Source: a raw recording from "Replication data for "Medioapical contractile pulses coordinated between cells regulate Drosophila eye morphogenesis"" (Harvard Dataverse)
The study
The authors film the apical surface of the retina in intact living Drosophila pupae, through the opened pupal case, during lattice remodelling, to study how actomyosin and Rho1 signalling relate to cell shape. Each ommatidium has four central cone cells and two primary pigment cells, framed by secondary (edge) and tertiary (corner) lattice cells and bristles.

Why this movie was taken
It is one of a set of recordings of Rho1-overexpressing eyes carrying different reporters (F-actin, active Rho1 or RhoGAP71E). Here grey is RhoGAP71E-GFP, a tagged Rho1-inactivating protein; the signal is weak and grainy. Overexpression was transient (GAL4/GAL80ts) per the paper; induction time and pupal age are not in the file. No stimulus during recording is listed. Single panel, 142 frames about 6.3 s apart, 0 to about 14.8 min, 0.085 µm per pixel, 63x confocal. One plane per time point, probably a projection of a thin apical stack, so depth is lost. Smoothing and fixed contrast were applied; bleaching, focus or drift may alter brightness. The deposit has no unperturbed control for this reporter.

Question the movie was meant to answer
Where is RhoGAP71E-GFP at the apical surface when Rho1 is overexpressed, and does its level or distribution, or cell shape, change over time?

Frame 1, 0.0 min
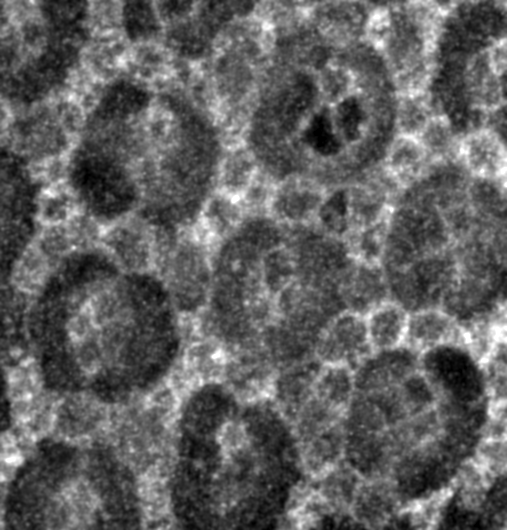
The pupal retina is an epithelium in which each ommatidium's four cone cells and two primary pigment cells are enclosed by lattice cells and bristle groups. At the apical surface, active Rho1 drives actin assembly through Dia and myosin II activation through Rok, so contraction and relaxation of the medial and junctional networks reshape the lattice cells. RhoGAP71E promotes Rho1's GTP hydrolysis, switching it off. In other systems, GAPs recruited after Rho activation help end contractile pulses; with Rho1 in excess, the movie asks where this brake sits and whether it changes as cells change shape.

At the start, RhoGAP71E is unevenly distributed among cell types. It is richest in the lattice, where it lines many cell outlines, gathers at some vertices and also forms a grainy apical pool; several small, rounded lattice-region profiles carry a strong rim around a dimmer centre. Most primary cells have little, and cone cells are usually intermediate. Neighbours of the same type differ too: two cone cells in one ommatidium are nearly empty, as is part of a primary cell in another. This may reflect reporter level, recruitment or apical depth. The lattice looks broad and irregular, perhaps because of excess Rho1, but one frame without a control cannot establish that, or reveal pulsing.

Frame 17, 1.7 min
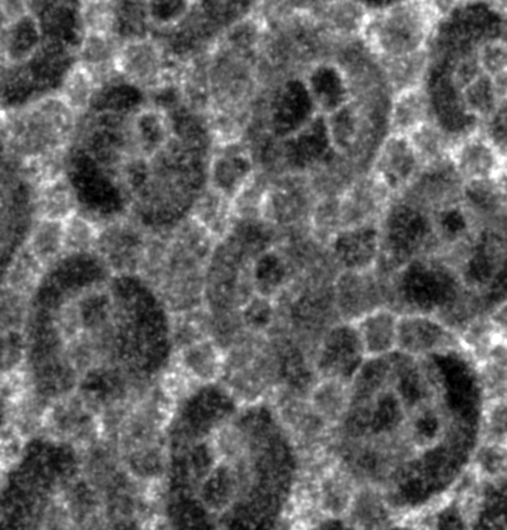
Cone cells are changing apical size and medial RhoGAP71E together, one cell at a time. In the top ommatidium the lower-right cone cell, nearly empty at first, narrows from about 10 to 5 µm² and its medial signal rises only after about 1.4 min, while its upper and left neighbours empty. A brake recruited to a contracting apex would look like this; in induced contractile waves in fly embryos, RhoA activation precedes RhoGAP recruitment by about 4 s [PMC10659369]. A domed apex moving through the imaged plane would also change outline and filling together, however, and neither Rho1 nor tension is visible here.

Elsewhere, cone cells in several ommatidia gradually lose medial signal but keep their borders, most clearly three in the lower-right ommatidium, and dim patches grow in primary cells at right. Such a slow, widespread trend could largely reflect focus drift through domed apices, which explains the opposite change in the top ommatidium poorly. The initial cone-cell differences were therefore not simply fixed reporter levels.

In the lattice, one dim profile beside the central ommatidium fills in by about 1.2 min, while a neighbour opens from about 0.8 min into a polygon with a dim centre and sharp rim. Along the lower-right ommatidium, a small, strongly rimmed profile widens modestly as its rim and centre both weaken, which fits either relaxation or the same drift.

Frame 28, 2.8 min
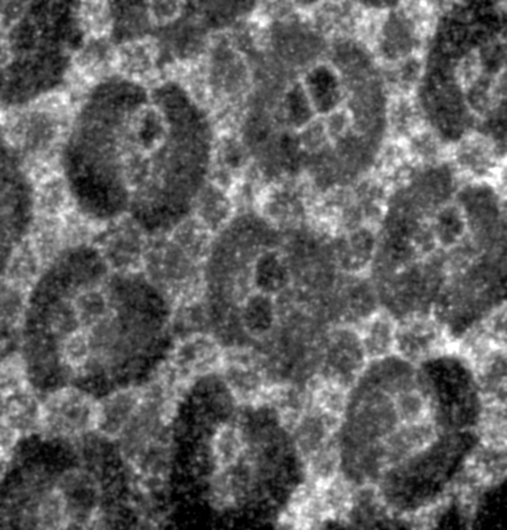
The cone cells' broad refilling near 2 min is not a Rho1 response: it happens between two consecutive frames, at 1.9 to 2.0 min. In that single step three dim cone cells in the lower-right ommatidium fill, as does the top ommatidium's lower-left one, dim patches in the right-hand ommatidium's primary cells shrink, and lattice outlines change too. The tissue does not jump sideways, yet it changes as much as over the whole preceding minute, so the recording was most likely refocused or interrupted. The gradual, shared dimming before it therefore probably owed much to focus drift, and differences across this step cannot be read as turnover or contraction.

After the step, real differences between cells remain. Two cone cells in the top ommatidium stay nearly empty beside a small, filled lower-right one, and the central ommatidium's lower cone cell widens from about 7 to 8 µm² as it becomes emptier. The lower-right ommatidium's primary cells remain unequal, suggesting differences in reporter level, recruitment or apical height.

Above that ommatidium, small lattice-region cells keep RhoGAP71E-rich borders. The broadest narrows only within the same step, so this is not evidence of contraction; its later grainy medial signal could be fresh recruitment.

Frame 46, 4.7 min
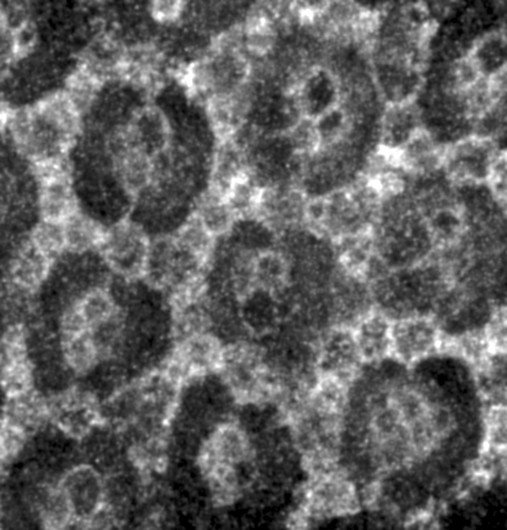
Cone cells change their apical RhoGAP71E one at a time, so a common focus shift cannot explain everything. In the top ommatidium the left nearly empty cell fills from about 3.5 to 3.8 min, its upper neighbour stays empty, and the small lower-right cell starts to widen and dims by 4.7 min. In the central ommatidium the upper cone cell narrows from about 9 to 5 µm² and fills from about 4.0 min, while the lower stays wide and depleted. Small, filled apices and wide, empty ones could mean contraction with local recruitment of the brake, or each cell's dome rising and sinking. Emptiness that persists for a minute or more thus need not mark a fixed difference; the lower-right ommatidium's dark primary cell partly fills too.

Between the top and right-hand ommatidia, the lattice keeps a concentrated RhoGAP71E patch that shifts and strengthens over the last half minute, while a nearby lattice cell shows a dim centre with sharp borders. The brake probably concentrates where Rho1 is active, but no contraction visibly accompanies it. The small cells above the lower-right ommatidium keep their rims, so junctional enrichment is steadier than medial signal.

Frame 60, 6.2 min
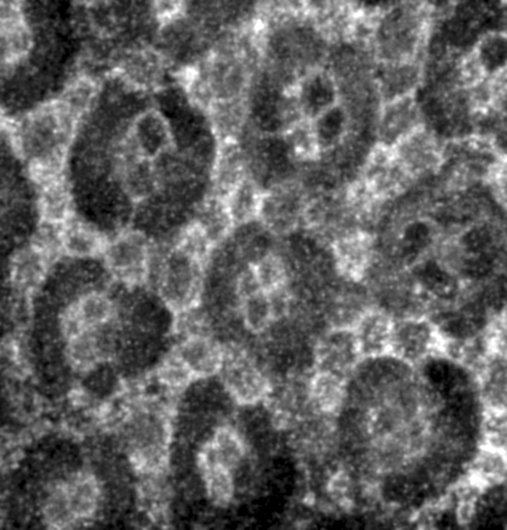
Cone cells keep exchanging their apical RhoGAP71E out of step, and their apical size changes with it. In the central ommatidium the lower cone cell, depleted since about 2.8 min, narrows from about 9 to 5 µm² and refills mainly between 5.5 and 6.0 min while its border stays sharp; its upper neighbour narrows and fills further. In the same interval the top ommatidium's lower-right cell does the reverse, widening from about 5 to 7.5 µm² as it empties. The upper-left ommatidium's upper cone cell also empties inside a clear rim, and the right-hand ommatidium opens three dim patches, most clearly after 5.7 min, as its earlier dim cone cell fills. Opposite changes this close together argue against a single focus shift. Individual apices may contract and recruit the Rho1 brake, but apices bulging and sinking one by one would look the same.

In the lattice, the concentrated patch between the top and right-hand ommatidia spreads into a weaker, grainy pool, while another gathers between the central and right-hand ommatidia. The medial pool therefore appears transient, perhaps following local Rho1 activity. The small cells above the lower-right ommatidium keep their rims, again favouring a steadier junctional pool, and no lattice cell shows a clear, sustained contraction.

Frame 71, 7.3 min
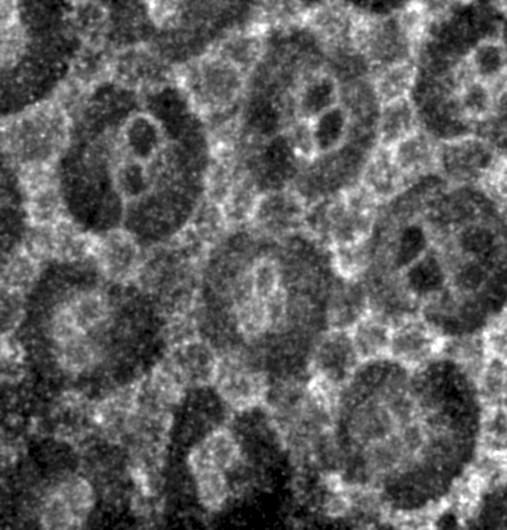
Cone cells in several ommatidia lose medial RhoGAP71E over this minute but keep it at their borders, while others still gain it. In the upper-left ommatidium, the lower cone cell dims mainly between 6.4 and 6.7 min and stays dim, while the upper one remains empty inside a strong rim of roughly constant size. The right-hand ommatidium's two left dim cells become emptier and more sharply bounded by 6.9 min, and the top ommatidium's lower-right cell stays wide, at about 8 µm², and nearly empty. Against this trend the central ommatidium's lower cone cell goes on narrowing, and its medial RhoGAP71E rises to about the lattice level by 7.1 min. A shared focus change may contribute to the losses but does not explain that gain; local recruitment and release of the brake, or bulging of individual apices, remain possible.

In the lattice, the patch between the central and right-hand ommatidia persists for the full minute and becomes more compact along one edge. Medial accumulations can therefore outlast a brief flicker, but without a visible matching contraction, linking this one to a Rho1 pulse remains a guess.

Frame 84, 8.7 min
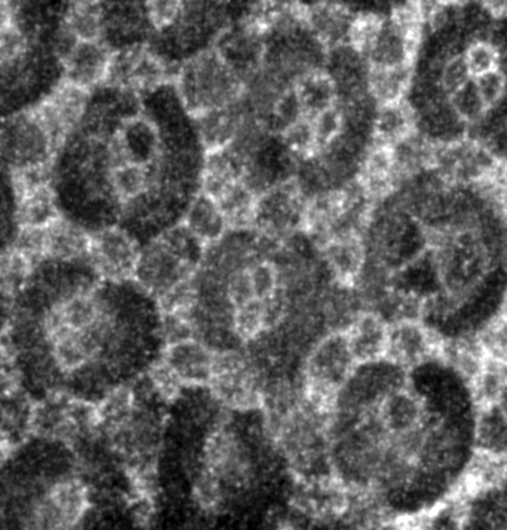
Cone cells regain apical RhoGAP71E in some ommatidia while others lose it, so last interval's losses were partly reversible. In the top ommatidium the lower-right cone cell narrows from about 8 to 3 µm²; its narrowing starts near 7.6 min, slightly before its medial signal doubles between about 7.9 and 8.7 min, and the upper one partly fills, leaving four outlined cells with grainy interiors. That order would suit a brake recruited once an apex contracts, though a moving dome is not excluded. The upper-left ommatidium's lower cone cell also refills, but its upper neighbour stays largely empty. In the right-hand ommatidium the right cone cells fill late while the left pair remains depleted. Conversely, the lower-right ommatidium's upper cone cell dims from about 8.3 min, and its depleted primary cell becomes more sharply bounded. These opposing changes again favour cell-specific recruitment or apical height over one focus shift.

In the lattice, the compact patch between the central and right-hand ommatidia disperses, leaving a dim-centred, rimmed profile. This medial pool thus lasted some three to four minutes but was transient; perhaps the brake leaves as local Rho1 activity falls. Without a Rho1 readout or clear matching shape change, that remains a guess.

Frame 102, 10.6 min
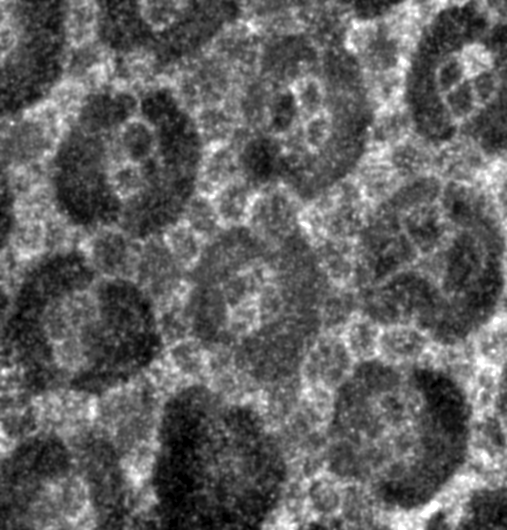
Cone cells keep redistributing apical RhoGAP71E, and one whole ommatidium now fades at once. In the bottom ommatidium the cone-cell cluster, close to lattice level at 8.7 min, loses about a third of its signal by 9.4 min together with its outlines, and its left primary cell becomes almost empty around 9.3–10.1 min. Because borders and medial pool go together across several cells, this ommatidium's apex has more probably sunk or tilted than shed its brake. In the right-hand ommatidium, by contrast, the right cone-cell profile loses medial signal by about 9.3 min and the upper one becomes distinct around 10.0 min, exposing four dim interiors around crossed borders; the left and lower ones then partly refill. RhoGAP71E at shared contacts there persists while the medial pool shifts between neighbours.

Elsewhere the changes oppose one another. The top ommatidium's left cone cell empties after 9.3 min and stays empty, while the lower-right ommatidium's dim upper cone cell fills by about 10.0 min. The top-right ommatidium's rimmed cone cell also fills as its left neighbour empties. A uniform focus shift fits this poorly; local brake recruitment or individual apices rising and sinking both fit.

In the lattice, the dim-centred profile between the central and right-hand ommatidia refills. Another, between the top and right-hand ommatidia, briefly shows a RhoGAP71E-rich rim around 10.0–10.3 min, then blurs. Neither shows clear contraction, so a Rho1-pulse link remains unproven.

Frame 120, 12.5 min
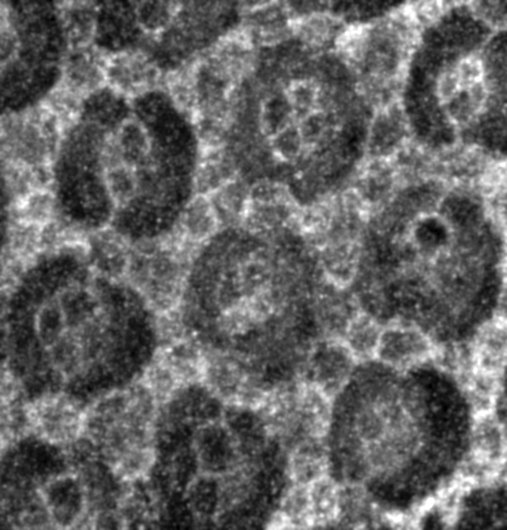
Cone cells keep redistributing apical RhoGAP71E, and one now does so to an extreme. In the right-hand ommatidium the upper cone cell becomes a rounded, nearly empty profile inside a strong rim. It takes shape by about 11.2 min, deepens by 11.9 min and persists, while its neighbours refill and their crossed borders fade. Its outline stays near 8–9 µm², so this is loss from the interior without contraction. The interior is darker than most of the surrounding primary-cell area, so the apex may have sunk or domed relative to the imaged plane; medial loss of the brake with junctional retention could also contribute.

Cone cells of the left and bottom ommatidia gain outlined, dim interiors from about 11.2–11.5 min, so the bottom one's borders return after their fading, whereas those of the lower-right ommatidium become more uniform. This regional pattern could include tissue tilt. The top ommatidium's left cone cell stays empty until 12.2 min, then partly refills, so that loss was also reversible; a dark primary-cell patch beside it fills only by about 12.2 min.

Lattice cells above the lower-right ommatidium keep their rims, without clear, sustained contraction.

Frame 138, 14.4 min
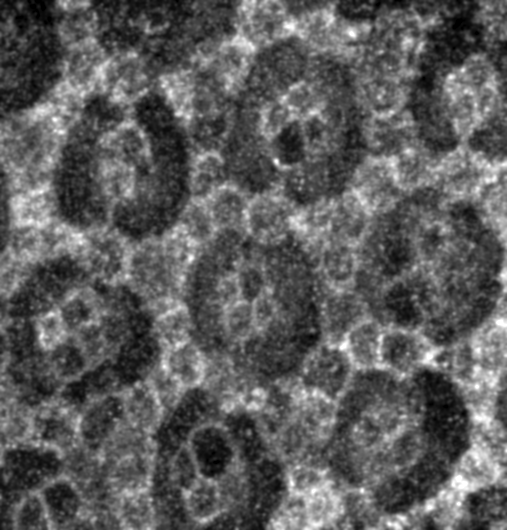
Cone cells pass through extreme apical depletion of RhoGAP71E and recover, each on its own schedule. The right-hand ommatidium's upper cone cell, still almost empty at 13.1 min, narrows from about 8.5 to 5 µm² and refills from about 13.4 min, and its rim fades by 14.4 min, so that state was reversible. The upper-left ommatidium's upper cone cell narrows similarly, from about 8 to 5 µm², with no clear medial gain yet. Meanwhile the top ommatidium's lower cone cell empties from about 13.4 min, and the bottom ommatidium's upper one, already dim, deepens from about 13.1 min and swells from about 12 to 14 µm² inside a sharp rim, while its lower neighbour refills late. Apices that contract before the medial brake builds up, and relax as it leaves, could do this over a minute or two, but domed apices moving through the imaged plane also fit.

The central ommatidium's cone-cell borders re-emerge from about 13.4 min, so their earlier indistinctness was not junctional loss.

Lattice cells above the lower-right ommatidium retain their rims without a clear, sustained contraction. Across the movie, RhoGAP71E stays lattice-rich and junctional enrichment is often steadier than the medial pool; its coupling to Rho1 remains unresolved.

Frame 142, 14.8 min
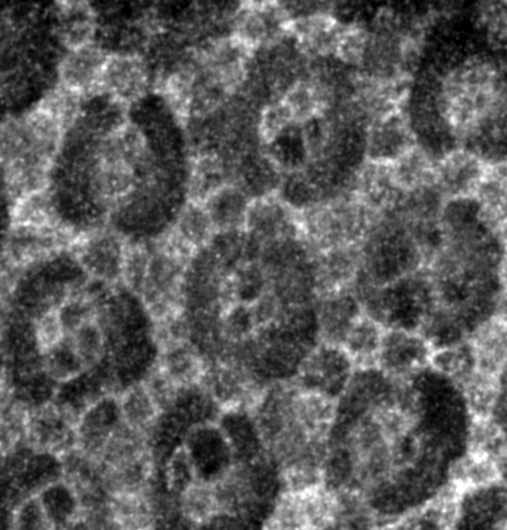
Cone cells largely hold their apical RhoGAP71E states over these last 25 seconds, consistent with marked depletion and recovery taking tens of seconds to minutes. The top ommatidium's lower cone cell and the bottom one's upper cone cell stay nearly empty, though the latter's rim softens. The central ommatidium's lower-left cone cell dims late, while outlines in the upper-left ommatidium fade; changes this brief could be recruitment or apical height.

The lattice cells above the lower-right ommatidium keep RhoGAP71E-rich rims, within the range they showed before. One of them looks smaller, by under a fifth, at 14.7–14.8 min, but its broader neighbour does not, and outlines this grainy vary as much from frame to frame, so no contraction can be claimed. Between the top and top-right ommatidia, RhoGAP71E appears as short streaks and a compact late patch, perhaps local recruitment, but without an active-Rho1 readout or control, neither pulsing nor an overexpression effect is established.

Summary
The pupal retina shapes its apical surface through actomyosin driven by active Rho1, and RhoGAP71E switches Rho1 off. Throughout this 14.8 min movie of Rho1-overexpressing tissue, lattice cells are richest in RhoGAP71E, at borders, vertices and in a grainy medial pool. Cone cells are usually intermediate and primary cells lowest.

Cone cells change most. They lose and regain medial signal over tens of seconds to minutes, often keeping sharp borders, and their apical outline changes too: small when filled, wide when empty. The top ommatidium's lower-right cone cell goes from about 10 to 3, back to 8 and again to 3 µm² between 0 and 8.7 min. Neighbours oppose one another: around 5.5–6.0 min the central ommatidium's lower cone cell narrows and refills while others empty. The broad refilling near 2.0 min happens between two frames and is a refocus or break in recording, not biology. The bottom ommatidium fades as a whole after 8.7 min and reappears from about 11.2 min, probably a height change.

Lattice medial accumulations also come and go; one between the central and right-hand ommatidia lasts three to four minutes and disperses by 8.7 min. Ommatidial layout persists, with no clear, sustained lattice contraction.

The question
The movie answers it partly. RhoGAP71E's location is fairly clear: lattice enrichment recurs at 0.0, 4.7, 7.3, 12.5 and 14.8 min, with borders usually more persistent than medial signal. Its distribution changes, most clearly in cone cells, and there it tracks shape: in the seven cone cells that could be followed, medial signal rose as the outline shrank (rank correlations −0.5 to −0.96), and in several narrowing began with or before the rise. A brake recruited to contracting apices fits, but so does signal concentrating in a smaller apex, or a dome moving through the imaged plane. Two rimmed lattice cells showed only weak, inconsistent size changes. A second Rho1-overexpressing eye shows similar out-of-step cone-cell filling without any jump. Without a control or active-Rho1 signal, neither movie can show what overexpression changed or whether the GAP follows Rho1, and total level cannot be judged.

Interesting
1. Neighbouring cone cells shrink and fill, or widen and empty, out of step (0–14.8 min). In induced waves in fly embryos, RhoA activation precedes RhoGAP recruitment by about 4 s [PMC10659369], so a delayed brake is plausible. I am confident of the asynchrony and the size link, not its cause. Full z-stacks with a membrane marker and an active-Rho1 reporter would separate contraction from apical height, alongside matched controls.

2. The lower-right ommatidium's two primary cells differ strongly at 0.0 min and still do at 14.8 min, despite partial filling of the darker one. Uneven transgene or reporter expression, or unequal apical height, could explain this. I am fairly sure of the difference, unsure of the reason. A co-expressed cytosolic reference and z-stacks would test it.

3. Small lattice-region cells above that ommatidium keep RhoGAP71E-rich rims to the end, varying less than their medial signal. They may hold a longer-lived junctional pool, perhaps a feature of tertiary or bristle-group cells. Confidence is moderate for the rims, low for identity. Cell-type markers and photobleaching recovery at rims versus medial apices would test this.

